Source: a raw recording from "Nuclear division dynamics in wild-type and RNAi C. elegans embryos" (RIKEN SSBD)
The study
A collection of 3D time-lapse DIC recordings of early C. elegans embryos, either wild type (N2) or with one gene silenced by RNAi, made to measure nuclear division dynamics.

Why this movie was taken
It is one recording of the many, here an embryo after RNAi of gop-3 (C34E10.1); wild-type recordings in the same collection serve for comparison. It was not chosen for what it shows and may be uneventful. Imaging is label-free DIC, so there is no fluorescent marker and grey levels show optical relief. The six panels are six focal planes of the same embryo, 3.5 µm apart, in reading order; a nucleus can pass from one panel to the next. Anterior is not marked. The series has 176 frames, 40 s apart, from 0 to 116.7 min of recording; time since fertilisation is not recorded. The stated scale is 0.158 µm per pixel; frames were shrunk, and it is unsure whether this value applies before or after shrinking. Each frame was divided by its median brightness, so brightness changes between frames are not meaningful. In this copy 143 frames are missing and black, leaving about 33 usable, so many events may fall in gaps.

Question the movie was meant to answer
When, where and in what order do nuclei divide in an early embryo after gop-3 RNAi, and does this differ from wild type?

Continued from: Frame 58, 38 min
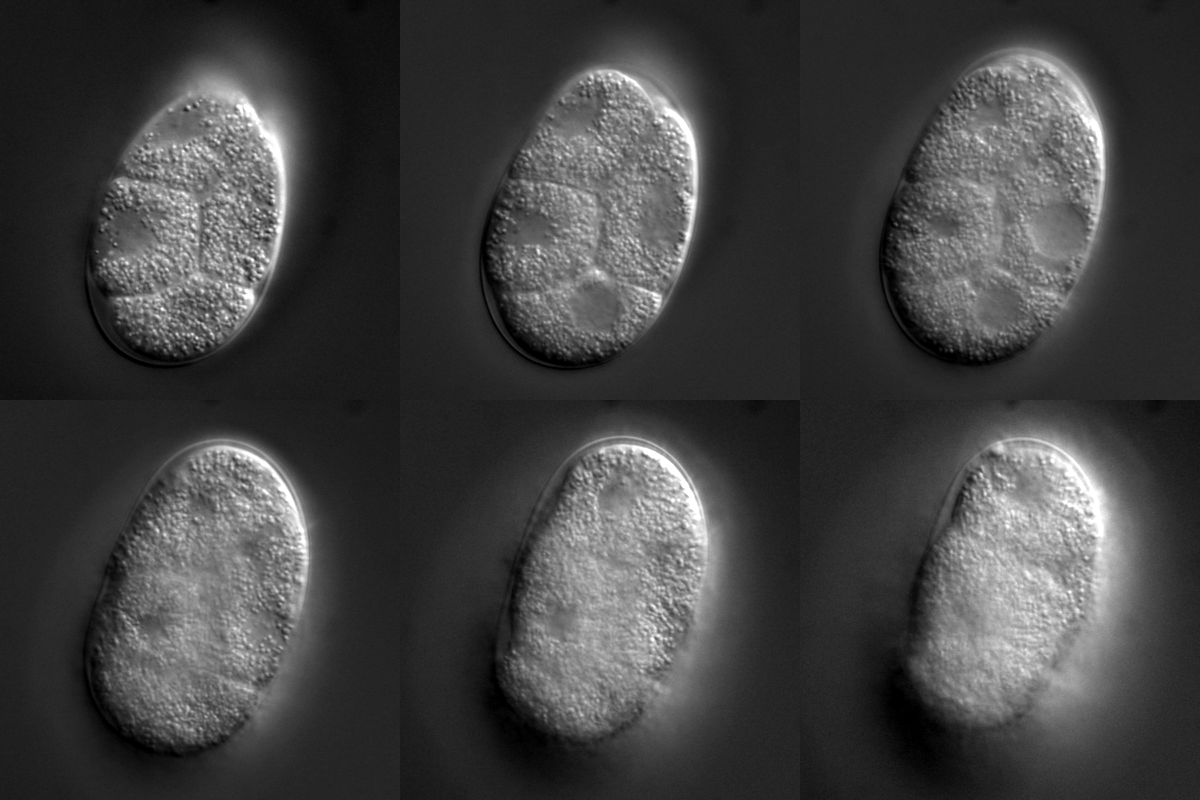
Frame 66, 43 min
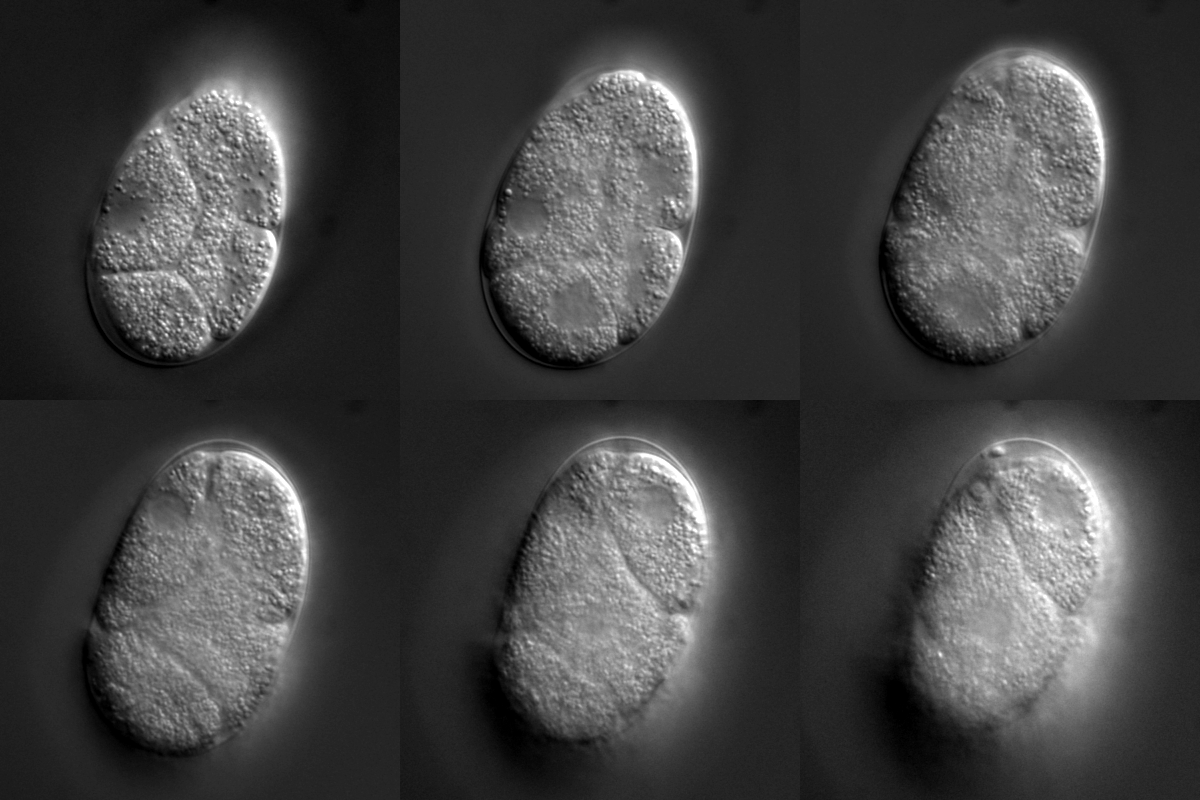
The AB pair has finished dividing and EMS has followed, so the embryo is moving from four cells toward eight. New borders cross the shallow and deep planes. Re-formed granule-free nuclei lie in the shallow dorsal cell, an ABp daughter, and in two places at the anterior end in the fourth and fifth planes, probably the two ABa daughters; the deep ABp daughter shows only a faint clearing. Most, perhaps all, of the four AB daughters have therefore returned to interphase.

EMS's large round nucleus is gone. A cleft now cuts its outer flank, with a granule-poor area just anterior and a small rounded cell just posterior. These are probably MS and E forming along the long axis, as in wild type, although closure and E's nucleus are unresolved.

P2 has shifted toward the dorsal side and rounded. Its crisp nucleus has become a ragged clearing, suggesting mitotic entry, but no furrow shows. The order AB pair, EMS, P2 thus looks wild-type-like. EMS's envelope breakdown fell in the gap, so its exact lag cannot be measured.

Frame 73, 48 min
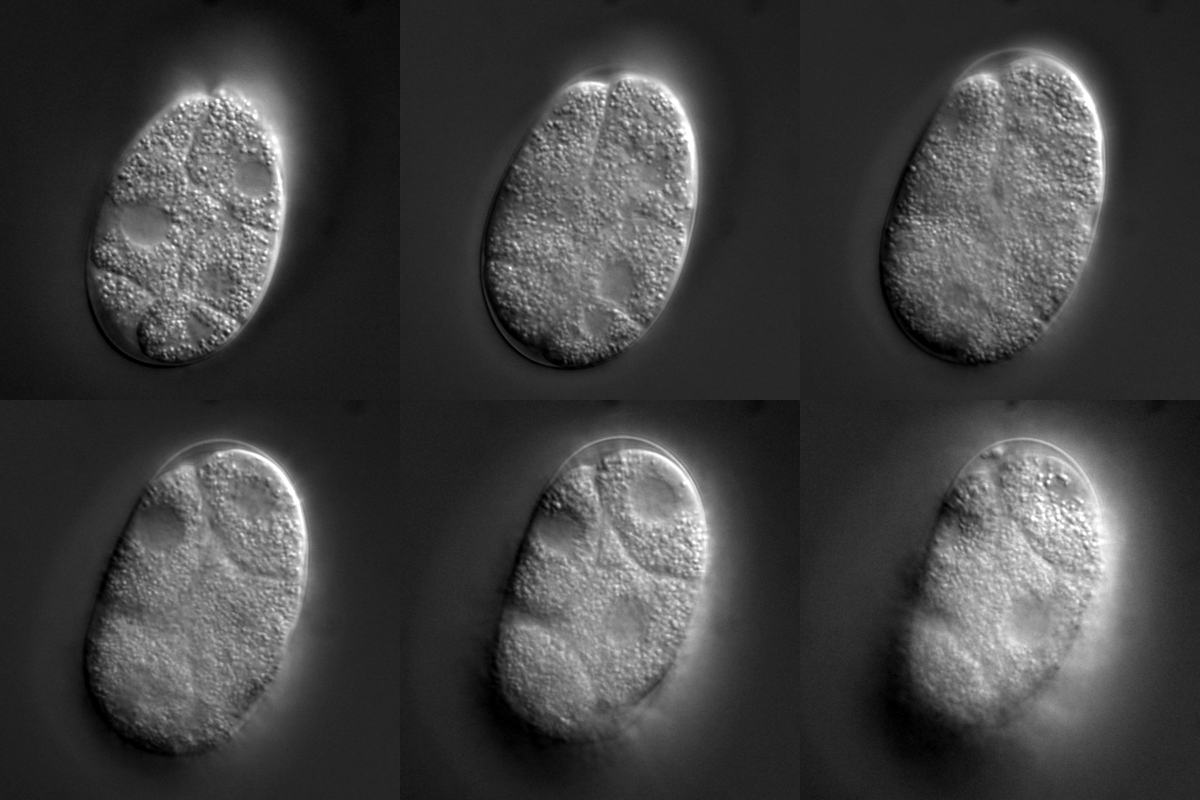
The embryo has reached a probable eight-cell stage: P2 has divided, and the other new cells have rebuilt interphase nuclei. P2 still filled the posterior dorsal corner at 45 min, but by 48 min a small, pinched-looking cell lies there in the shallow planes, next to E's nucleus, while a larger rounded cell lies deeper. The small one is probably P3 and the larger C. The furrow's path cannot be followed, but unequal sizes would suit continued PAR-dependent asymmetry in the germline lineage.

EMS's division now looks complete. MS and E each have a nucleus flanking the former cleft, which is now a thin border. The two ABa daughters now have large, crisp nuclei, one in the dorsal anterior cell in the middle planes and one in its deeper, more ventral sister, with a sharp border between them. As re-forming nuclei import protein and swell, their outlines sharpen. P2's division after EMS keeps the wild-type-like order, with no nuclear division visibly missing so far.

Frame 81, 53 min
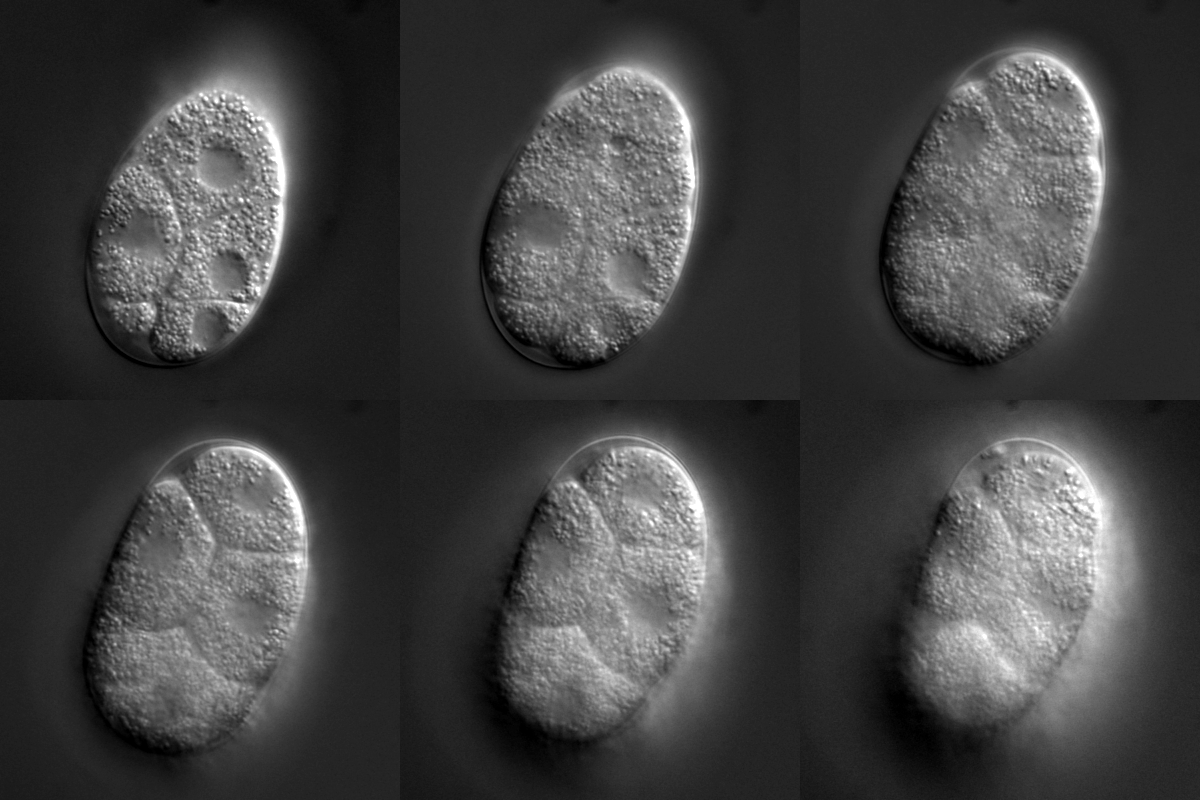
The four AB granddaughters are probably entering mitosis together, while MS, E and P3 remain in interphase. At 50 min the AB cells still have rounded, granule-free nuclei. By 53 min the nucleus of the shallow ABp daughter has become a diffuse, ragged clearing, the ventral ABa daughter's has shrunk and lost its rim, and those of the two remaining deep AB cells have faded. This fits envelope breakdown, although changes in focus may add to the fading; no new AB furrow is visible. In contrast, MS, E and P3 keep distinct round nuclei. C's nucleus is unresolved.

This near-synchrony supports the lineage assignments. About 17-18 min have passed since the previous AB breakdown, against about 13-15 min in three wild-type recordings of this collection, so the cycle looks modestly slow. Lower temperature during recording would do the same, so *gop-3* RNAi need not be the cause.

The embryo has also rearranged. MS's nucleus has moved inward from the flank, and MS now appears to fill the shallow anterior region where a border with the dorsal ABa daughter was visible at 48 min. Deeper AB borders have become sharper and more angular, probably as cortical tension and adhesion shift contacts inside the shell.

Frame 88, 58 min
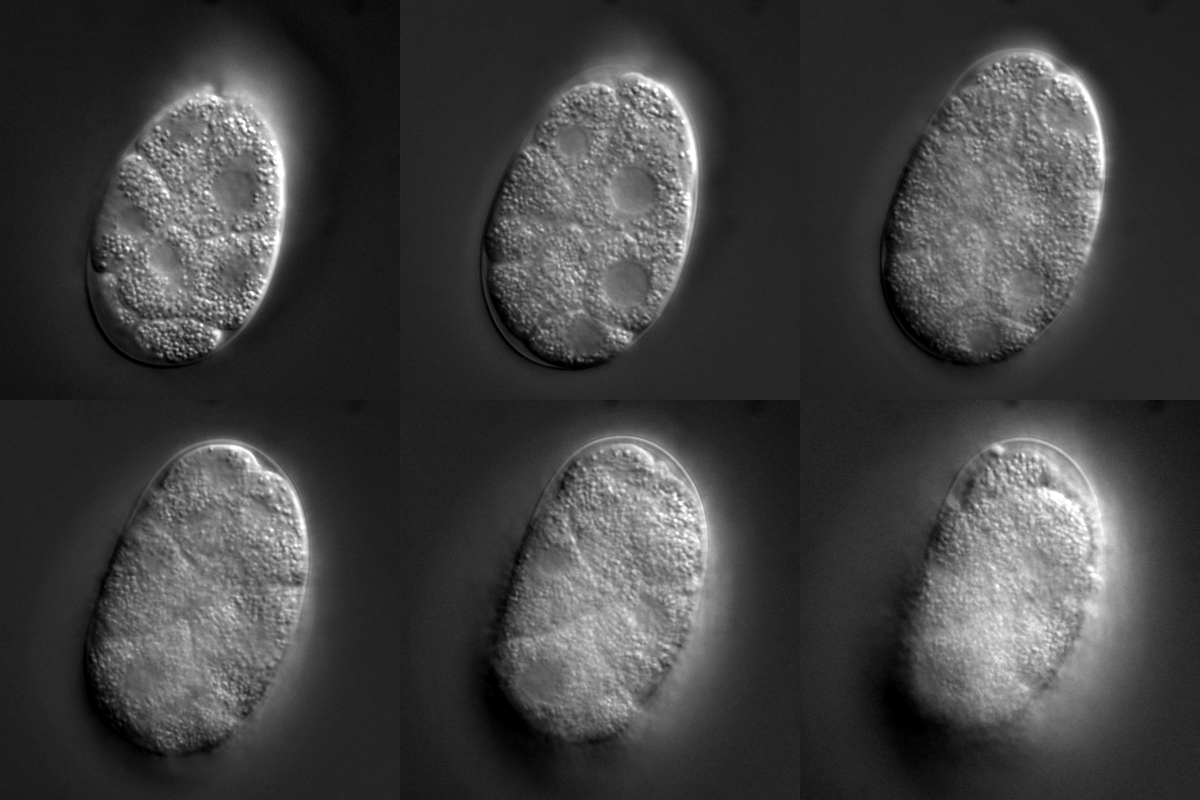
The AB lineage has probably finished, or nearly finished, another synchronous round, taking the embryo to about twelve cells. This supports the mitotic entry inferred at 53 min. The shallow ABp daughter's single ragged clearing has been replaced by a distinct nucleus and a fainter clearing beside it, probably its two daughters returning to interphase. Small rounded nuclei now lie in the dorsal anterior and ventral anterior regions, and a new cleft notches the anterior end across several planes. Another deep nucleus lies on the dorsal flank, so several AB daughters have rebuilt envelopes, but not all eight nuclei can be counted.

MS and E still have large, crisp nuclei and have not divided, preserving their lag behind AB. C's probable nucleus is now visible deep in the posterior. P3 remains undivided and forms a flattened posterior cap. P3's and E's nuclei appear deeper, perhaps displaced by dividing neighbours, although focus drift could contribute. Nothing indicates a nuclear division failure after *gop-3* RNAi.

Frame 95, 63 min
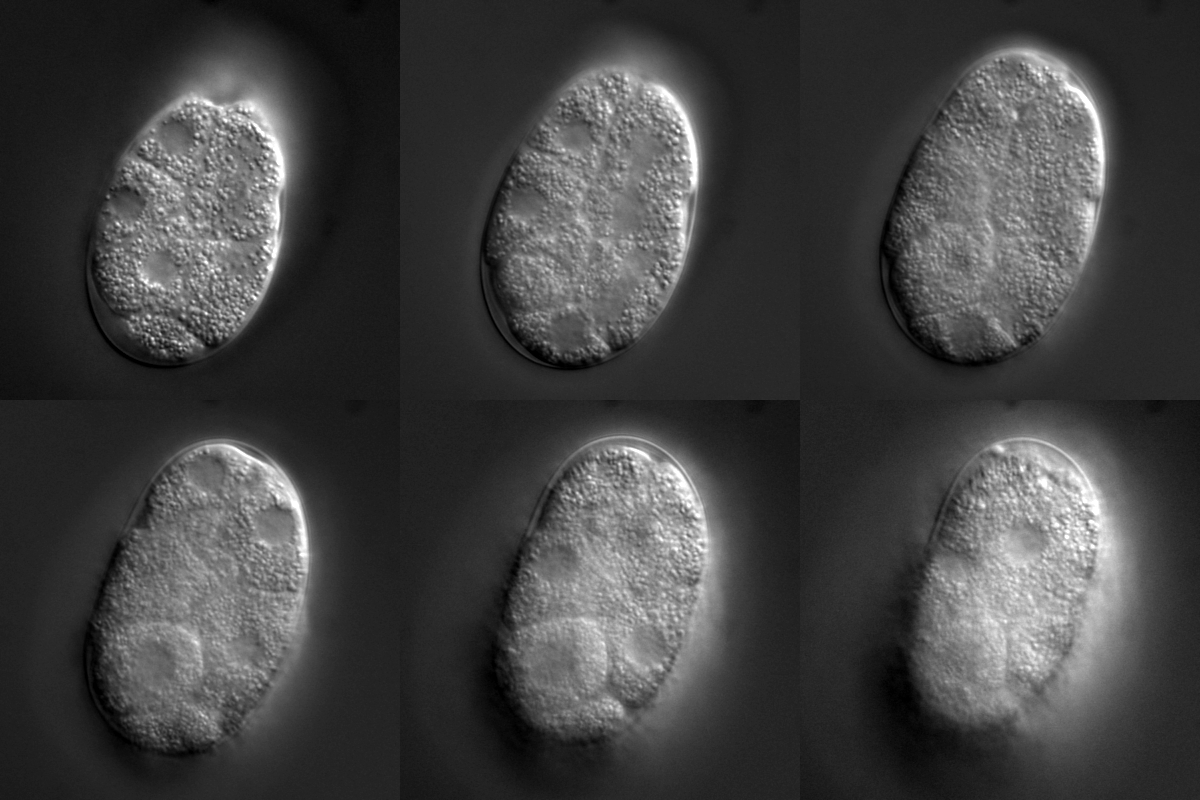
MS and E have now entered mitosis, about one round behind AB in the expected order. Their large, crisp nuclei have gone. In MS, two diffuse granule-poor patches now lie one anterior of the other in the second plane, with a notch in the ventral flank between them. This suggests anaphase along the long axis and perhaps early furrowing. E shows only a vague clearing, so its stage is unresolved. In wild type, both cells also divide roughly anteroposteriorly.

About eight separate small nuclei can now be traced across the shallow and deep AB regions, confirming that AB completed the round inferred at 58 min and returned to interphase.

C has become strikingly round and sharply bordered through the deeper posterior planes, with a broad, smooth centre. Increased cortical tension during mitotic rounding would explain this, so C is probably preparing to divide or in early mitosis. P3 keeps a nucleus and remains undivided, last as expected. *gop-3* RNAi still causes no obvious change in order.

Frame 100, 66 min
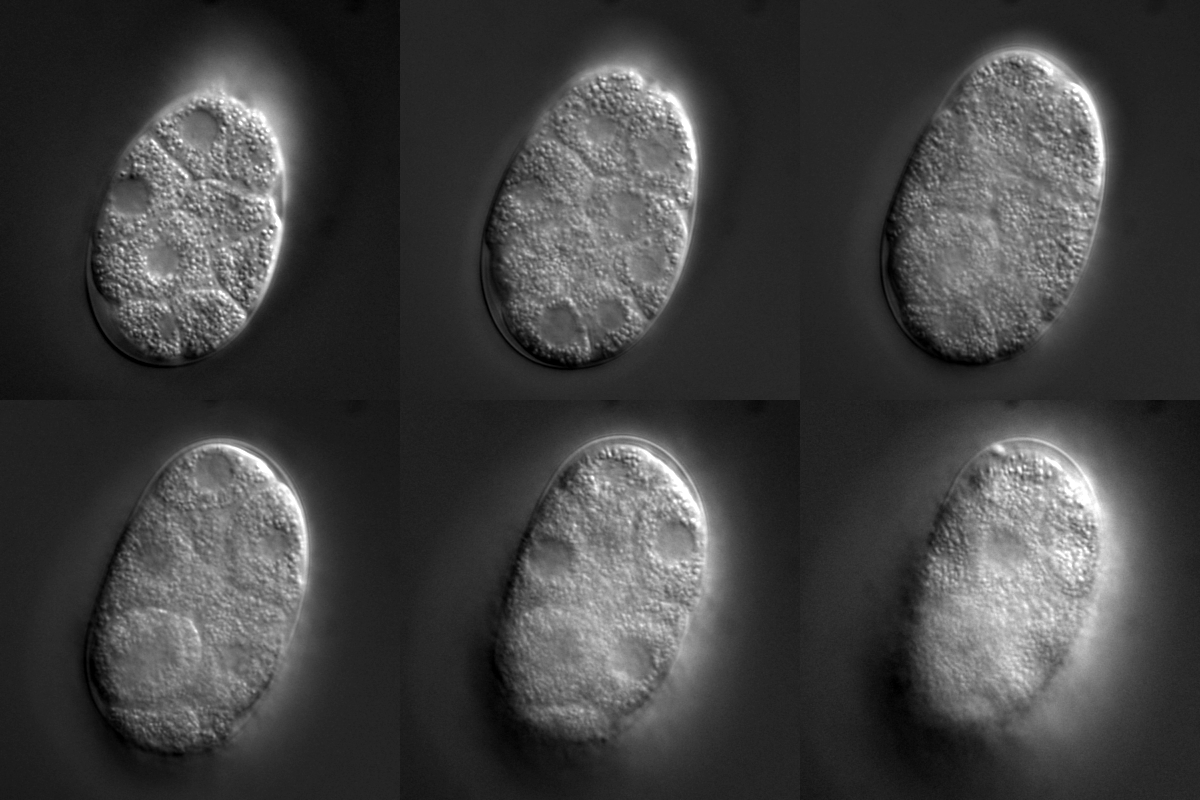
MS and E have completed nuclear division within about three minutes, taking the embryo to about 14 cells. In the second plane, the two diffuse MS patches are now separate rounded nuclei. Two more nuclei follow posteriorly along the ventral side, the last beside P3's nucleus and separated from it by a border. These are probably MSa, MSp, Ea and Ep, from roughly anteroposterior divisions. P3 had an intact nucleus at 63 min, so the posterior pair is unlikely to be P3's own daughters.

Sharp borders now divide the shallow cells, probably because furrows have closed and cortical tension has reshaped their contacts.

C remains round, but its centre is broader and more diffuse with no clear nuclear rim. It has probably passed envelope breakdown; no furrow is visible and focus limits staging. The AB nuclei remain intact, some larger and clearer, consistent with interphase import. The order AB, MS/E, C, then P3 still looks wild-type-like.

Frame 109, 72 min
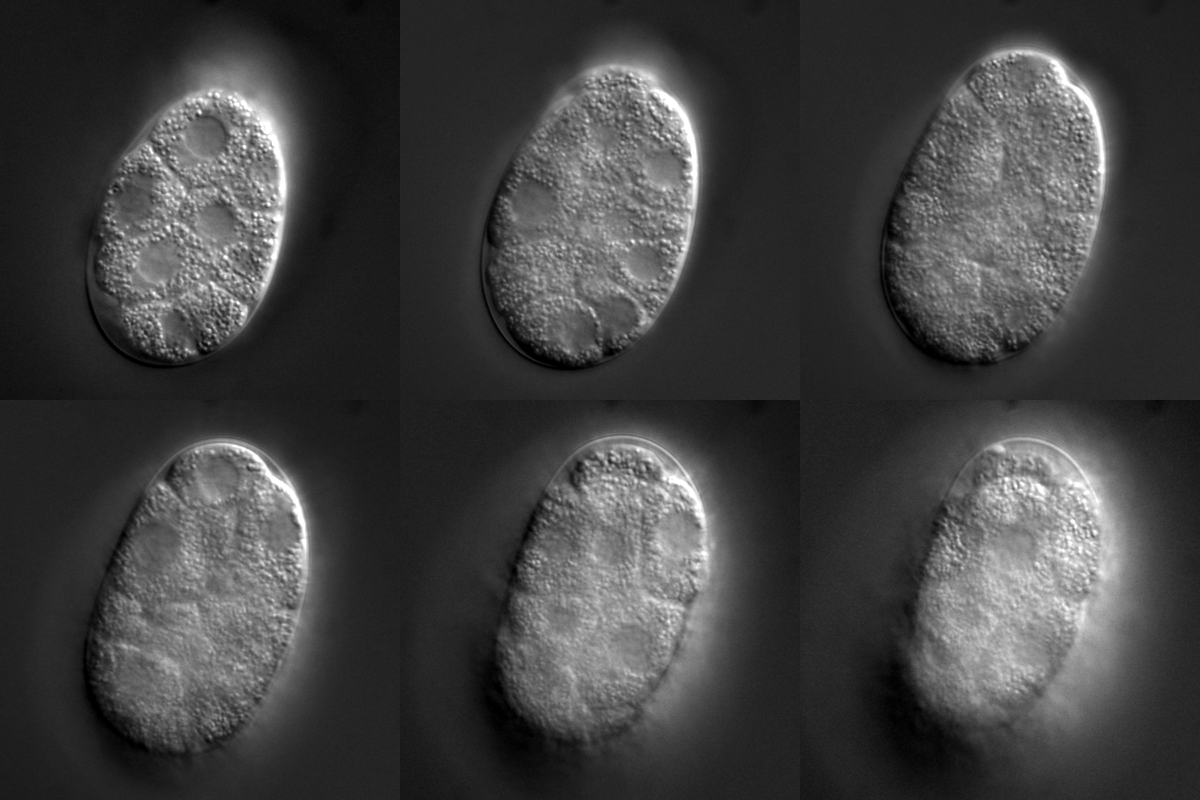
C has probably divided, taking the embryo to about 15 cells, with P3 still to follow. The large round cell of 66 min has lost its continuous outline. Its former territory in the deeper posterior planes now holds at least two smaller pale clearings, one anterior of the other, with new border segments near them. They are probably the re-forming nuclei of Ca and Cp, although focus leaves complete furrow closure unresolved. The loss of C's rounded shape also fits relaxation of mitotic cortical tension.

The presumptive MS daughters have intact, larger nuclei, and MSp's now lies in the shallowest plane, so the cell has probably moved toward the surface. P3 and its E-lineage neighbour also retain nuclei. Several AB nuclei remain rounded and enlarged, roughly 19 min after the last inferred AB breakdown. In wild-type recordings of this collection the same AB cells re-enter mitosis after about 16-17 min, so this embryo is again running late; RNAi or a cooler recording could account for it.

Anterior AB cells have drawn away from the shell in the deepest planes and sharpened their borders, probably through changes in cortical tension and packing.

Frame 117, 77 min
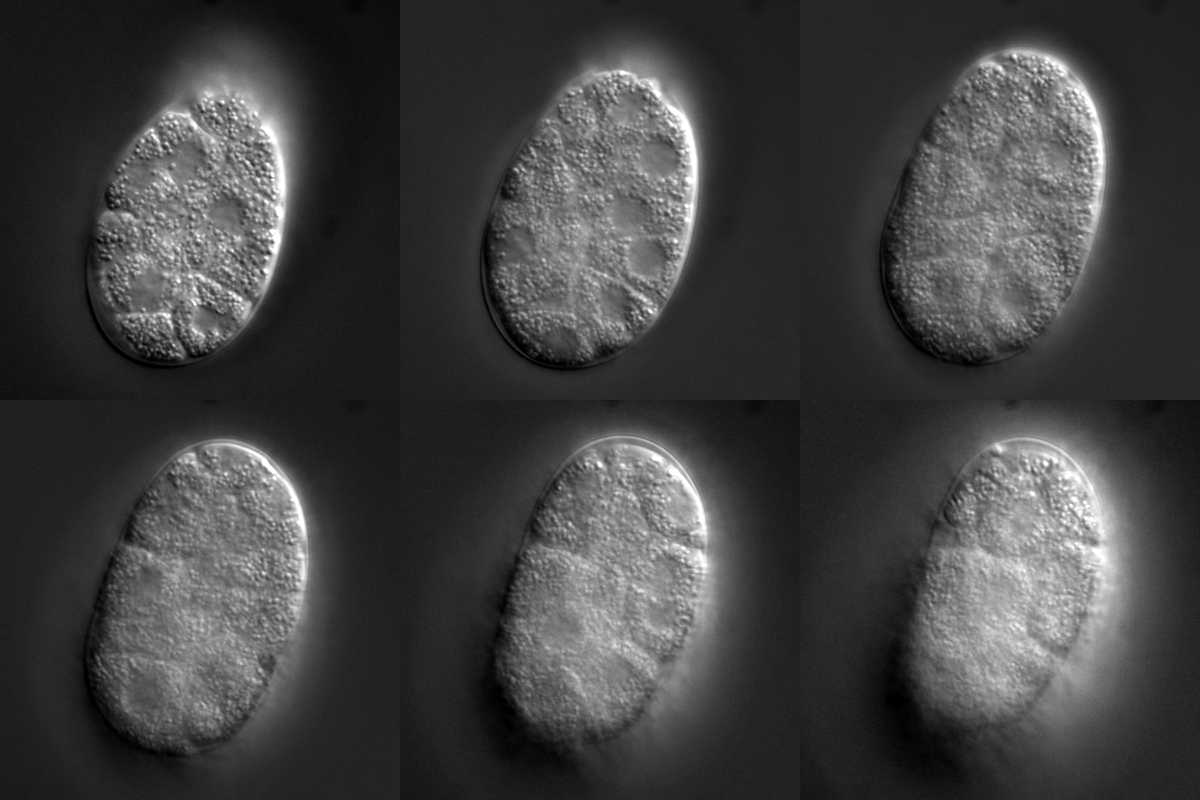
The AB lineage has entered another near-synchronous mitosis, and some cells are already cleaving. At 75 min, the anterior shallow AB nucleus was elongated and losing its outline, while a dorsal posterior one had become a broad clearing. By 77 min, broad clearings and deep clefts mark the shallow anterior and dorsal AB cells, and the large anterior nucleus in the fourth plane is gone. A sharp transverse boundary and a new flank cleft cross the deep planes, where anterior cells spread back toward the shell, probably as furrowing and mitotic tension repack them. The embryo is heading for 16 AB cells, but not every division can be traced. Entry between 72 and 75 min comes about 20 min after the previous round, against 16-17 min in wild-type recordings, so the modest slowing persists.

MSa, MSp, Ea and Ep keep nuclei, preserving their lag behind AB. P3 has probably divided. At 72 min the posterior tip held two nuclei, P3's and Ep's. At 75 min P3's nucleus was ragged and its cell stretched across the tip. By 77 min a border splits it into two small cells, each with its own nucleus, while Ep's nucleus remains as a third at another depth. They are probably D and P4, so the order AB, MS/E, C, P3 is complete, with P3 following closely on this AB round.

